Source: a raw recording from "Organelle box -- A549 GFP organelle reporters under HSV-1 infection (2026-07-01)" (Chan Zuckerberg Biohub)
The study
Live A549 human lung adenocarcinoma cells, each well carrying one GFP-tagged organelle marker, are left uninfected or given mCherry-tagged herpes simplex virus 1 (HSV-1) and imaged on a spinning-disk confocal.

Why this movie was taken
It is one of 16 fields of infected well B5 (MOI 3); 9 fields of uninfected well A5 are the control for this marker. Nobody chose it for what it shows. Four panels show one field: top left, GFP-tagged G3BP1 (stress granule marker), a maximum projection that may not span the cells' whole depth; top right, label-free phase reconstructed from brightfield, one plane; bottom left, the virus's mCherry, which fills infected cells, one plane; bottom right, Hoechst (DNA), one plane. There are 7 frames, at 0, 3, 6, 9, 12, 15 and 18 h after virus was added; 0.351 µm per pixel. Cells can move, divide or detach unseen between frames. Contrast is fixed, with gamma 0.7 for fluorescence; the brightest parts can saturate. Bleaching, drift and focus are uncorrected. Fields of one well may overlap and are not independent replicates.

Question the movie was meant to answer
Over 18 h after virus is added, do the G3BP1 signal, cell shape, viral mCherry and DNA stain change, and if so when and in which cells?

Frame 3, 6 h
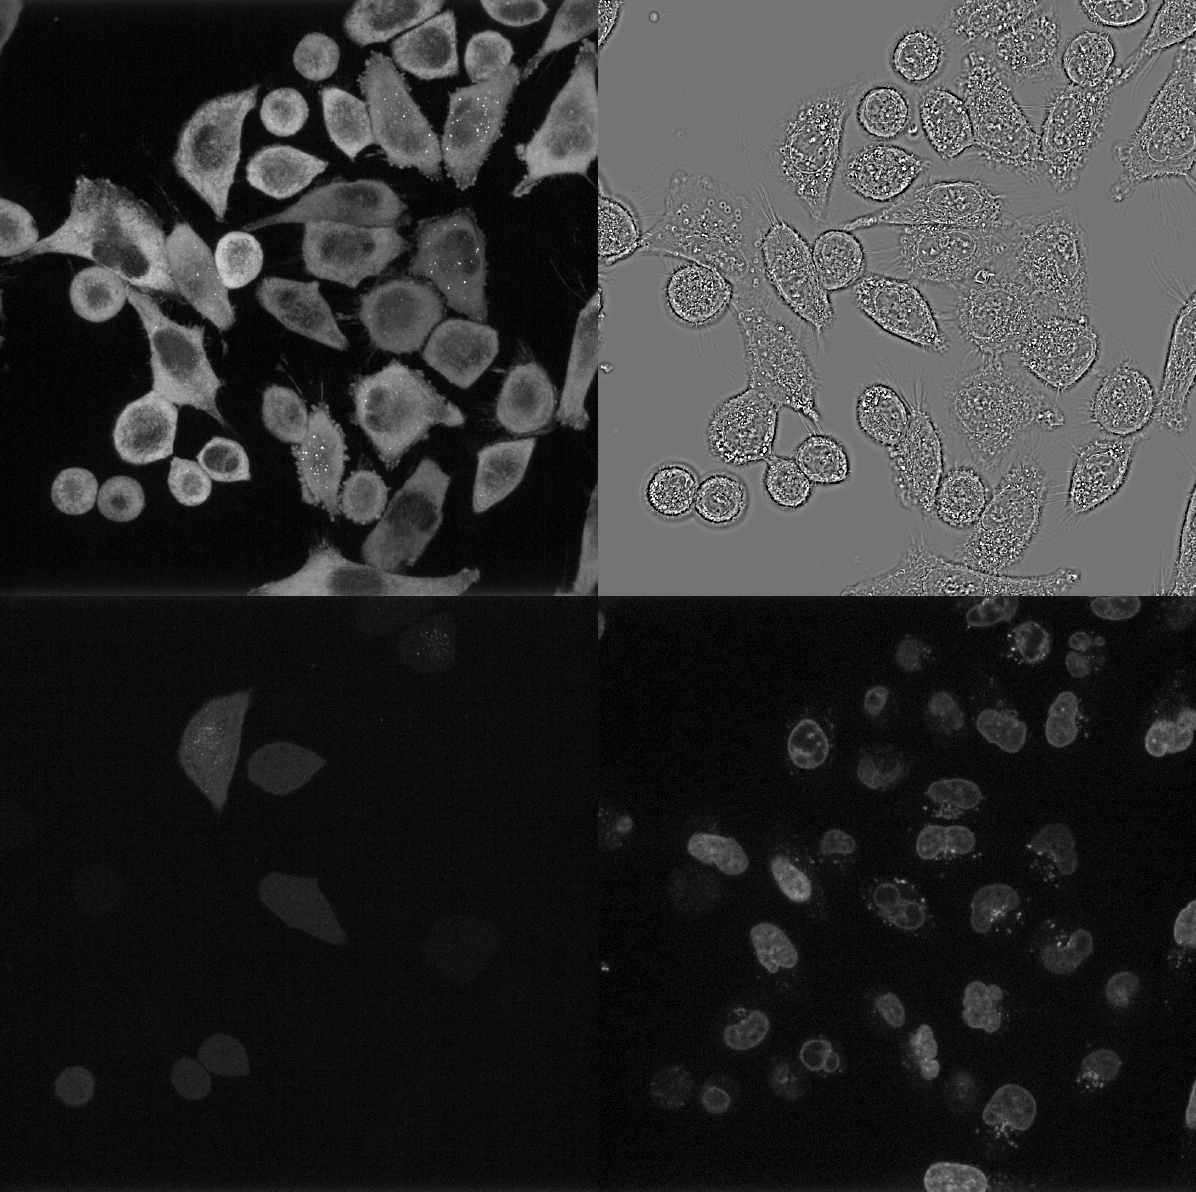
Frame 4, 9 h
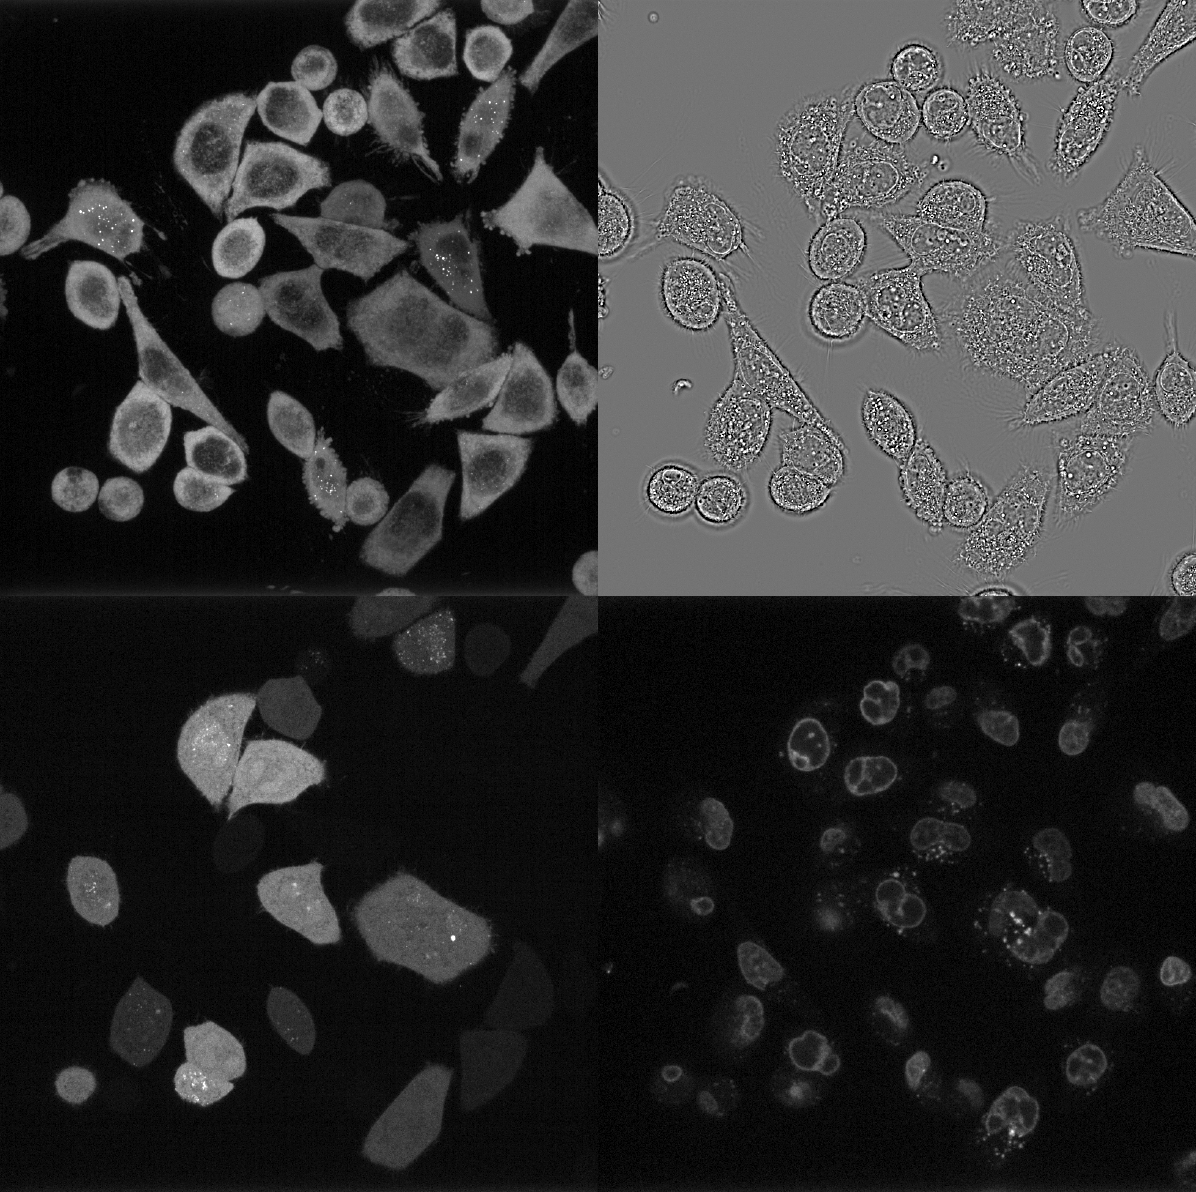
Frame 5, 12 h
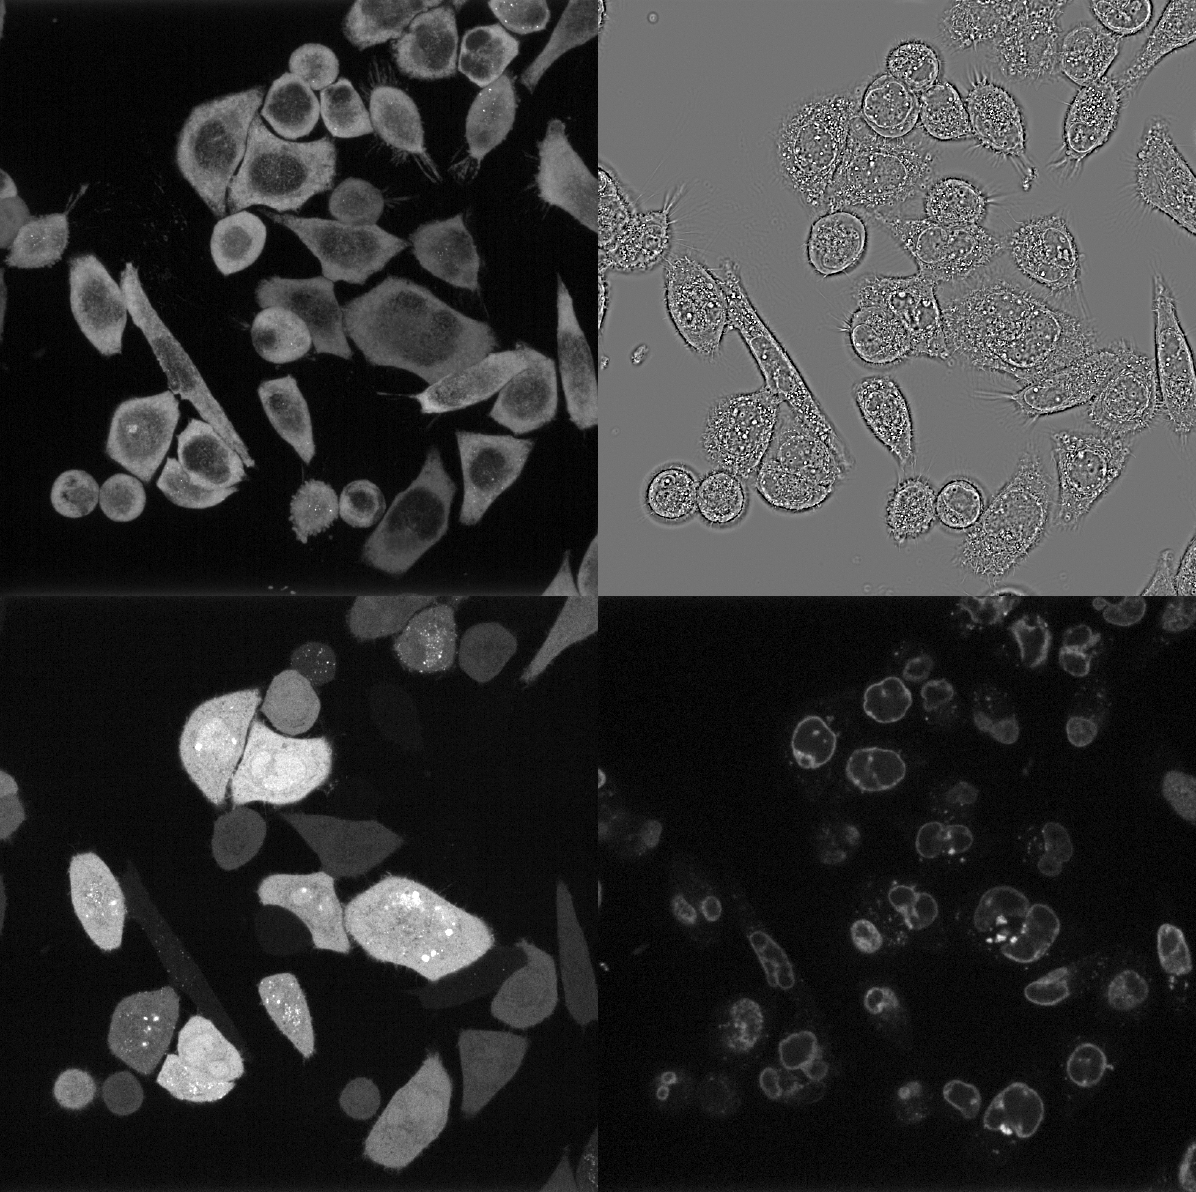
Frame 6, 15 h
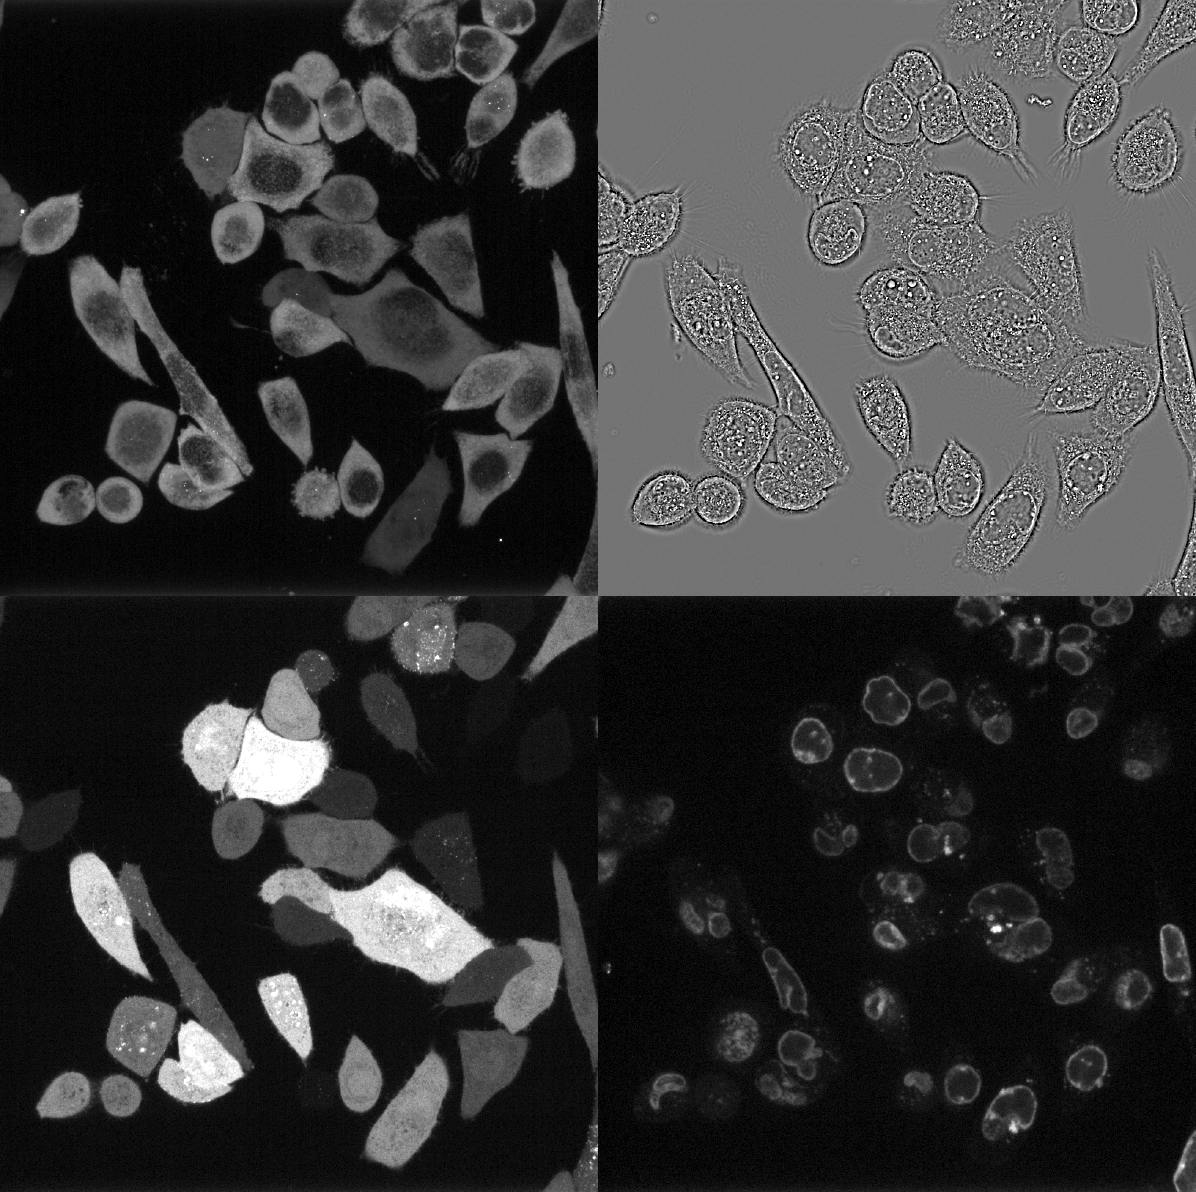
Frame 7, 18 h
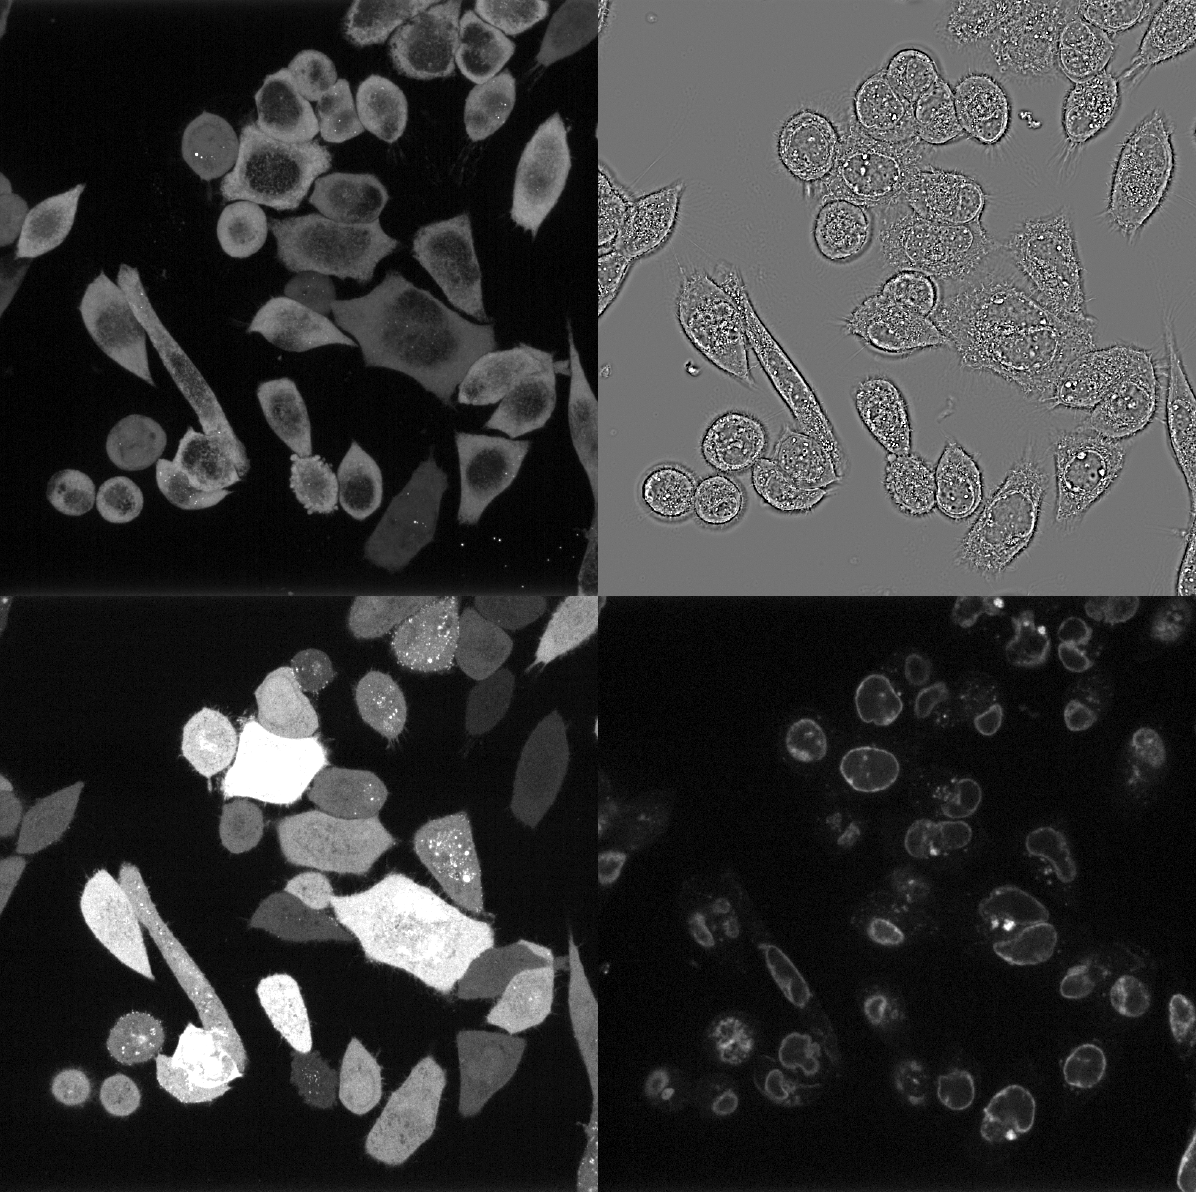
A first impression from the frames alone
Cytoplasmic G3BP1-GFP dims and nuclear exclusion is lost in a subset of infected cells that keep mCherry. Seen: these cells lose the dark nuclear outline. In three of them nuclear signal rises as cytoplasmic signal falls, as measured in the notes. One stays spread, and one has mottled chromatin rather than a hollow nucleus, so neither rounding nor the most advanced nuclear stage is required. Retained mCherry argues against gross plasma-membrane rupture. Known: HSV-1 remodels the nuclear envelope and pores. Inference: the nuclear barrier may fail selectively, or G3BP1 may be actively relocated, together with some loss of protein. Maximum projection could fill in a nuclear shadow in thickened cells.

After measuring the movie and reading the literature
Some herpes-infected cells lose nuclear exclusion late
Late in herpes infection, 10 followed cells let a protein normally kept out of the nucleus spread evenly through the cell, in most of them within about three hours, but whether the nuclear envelope itself opens was not tested.

What the claim needs most cannot be run here: there is no single-section GFP, no envelope marker, no inert large reporter and no test for cut GFP. The change in GFP pattern is seen; its mechanism is inferred.

G3BP1 is a cytoplasmic RNA-binding protein, and its GFP fusion leaves the nucleus as a dark hole. In many infected cells the hole survives to 18 h, even in a very bright mCherry cell (N/C 0.37 to 0.24). In others it disappears. I followed 10 such cells: four in the main movie, one, one and four in three other infected fields of the same well. They were chosen by outcome, so they give no rate. The named half-moon, spread and small cells go from 0.24-0.35 at 12 h to 0.95-1.03 at 18 h; the lower-left cell, partly filled since 9 h, reaches 0.81. Cytoplasmic GFP falls in all 10 and nuclear GFP clearly rises in 8.

The GFP is a projection, and rounding can fill in a nuclear shadow; round uninfected-looking cells do score high. For the set this is unlikely to be the whole story: 9 of 9 profiled cells reach parity across the nuclear edge and 7 of 9 have a GFP dip at the Hoechst rim, including two cells that stay spread. Two other4 cells lack a clear dip and a clear nuclear rise, and could be artefact.

In the stricter screen, high N/C was found in 0 of 49 mCherry-positive nuclei at 6-12 h, 5 of 36 at 15 h and 5 of 35 at 18 h; mCherry-low cells of the infected well gave 5 of 115 and uninfected cells 2 of 236. Yet some round, dim cells outside that screen look even from 6 h, so late and abrupt describes the followed cells, not all.

Mixing nucleus and cytoplasm explains most dimming in the one cell measured; some loss is possible.

Nuclear mCherry grew little from 15 to 18 h in 9 even cells (median x1.06) against 16 excluding cells (x1.41; p=0.005), but 4 of those 16 were equally flat, and the test was post hoc in one well. It is a lead.

Barrier loss is my preferred reading (about 60%); free GFP cut from G3BP1 is the main rival (about 20%). The reader's observation stands; selective barrier failure versus relocation is untested, though parity argues against active import.

Envelope and pore damage in HSV-1 is known from electron microscopy (PMC6584977), and dextran leakage from adenovirus-infected A549 nuclei (PMC8657697). Following it live in single HSV-1-infected cells is what remains new.

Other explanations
1. GFP cut free from G3BP1 and small enough to pass intact pores: about 20%. For: gives N/C about 1, as even as free mCherry. Against: needs near-complete cutting within 3-6 h (inference). No test of this was possible.
2. Projection, rounding or focus artefact: about 8% for the set. For: GFP is a projection; round cells give high N/C without mCherry; half-moon, lower-left and small cell round up; other4 C lacks rise and dip. Against: the spread lower-right cell and other4 A, which stay spread, have nuclear rises (43 to 95, 98 to 121) and rim dips; a cytoplasmic layer over an empty nucleus should not give parity with a dip only at the rim.
3. Active G3BP1 import or export block: about 8%. Against: ends at parity (0.89-1.11), with no nuclear excess.
4. Plasma-membrane rupture, bleaching or protein loss as sole cause: about 4%. Against: mCherry retained, nuclear GFP rises in 8 of 10, neighbours unchanged. Some protein loss alongside is possible (-28% summed GFP in the spread cell).
A general late-death or energy-failure programme could lie upstream of 1 or of barrier loss; untested.

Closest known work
Nearest: PMC6584977 (opened): fixed HSV-1-infected Vero cells; EM shows dilated nuclear pores at 12-16 h and impaired envelope, promoted by Us3, and it reviews envelope breakdown in HSV-1 and other herpesviruses. Same: late envelope/pore damage. Differs: fixed structure; no protein leakage or followed single cells in the passages read.
PMC8657697 (opened): adenovirus 5 in A549; 70 kDa dextran enters nuclei of semi-permeabilised infected cells (cytoplasm/nucleus 1.25 uninfected, 1.03 infected), less lamin A/C, envelope lesions. Same: functional barrier loss in A549. Differs: another virus, end-point assay.
PMC5378911 (opened): HSV-1 chromatin channels and larger nuclei; no permeability test in passages read.
PMC13228041 (opened): lamin A/C declines at 12-24 h of HSV-1; no permeability test in passages read.
PMC12666860 (opened): review; passages read do not describe this.
Not opened: PMC6107581, PMC8146395, PMC13506004.
Left as new: the live, cell-by-cell loss of exclusion of a large cytoplasmic protein in HSV-1 infection, with unaffected neighbours. The link to slow mCherry is a lead.

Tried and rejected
- Loose N/C screen of all nuclei: rejected as a rate; rounded, out-of-focus and crowded cells score about 1 without mCherry.
- First mCherry comparison (14 vs 27 intervals, x1.08 vs x1.38, p=9e-5) counted cells more than once and required dim cytoplasm; a check (p=0.006) counted two nuclei of one cell separately. Replaced by one value per cell. Dropping the dimness rule left the same set.
- Some hand regions fell outside cells (neighbour at 9 h, binucleate-cell mCherry); not used.
- GFP mass by connected components and outlines of half-moon and other4 A merged neighbours; only the spread cell is quoted.
- other3 I and J in checks are two nuclei of one cell; counted once.
- mCherry N/C as a barrier test: no difference, uninformative.
- A check gave no output; rerun in parts. Two last searches were refused, so G3BP1 redistribution in other viruses and UL31/UL34 envelope breakdown were not fully searched.

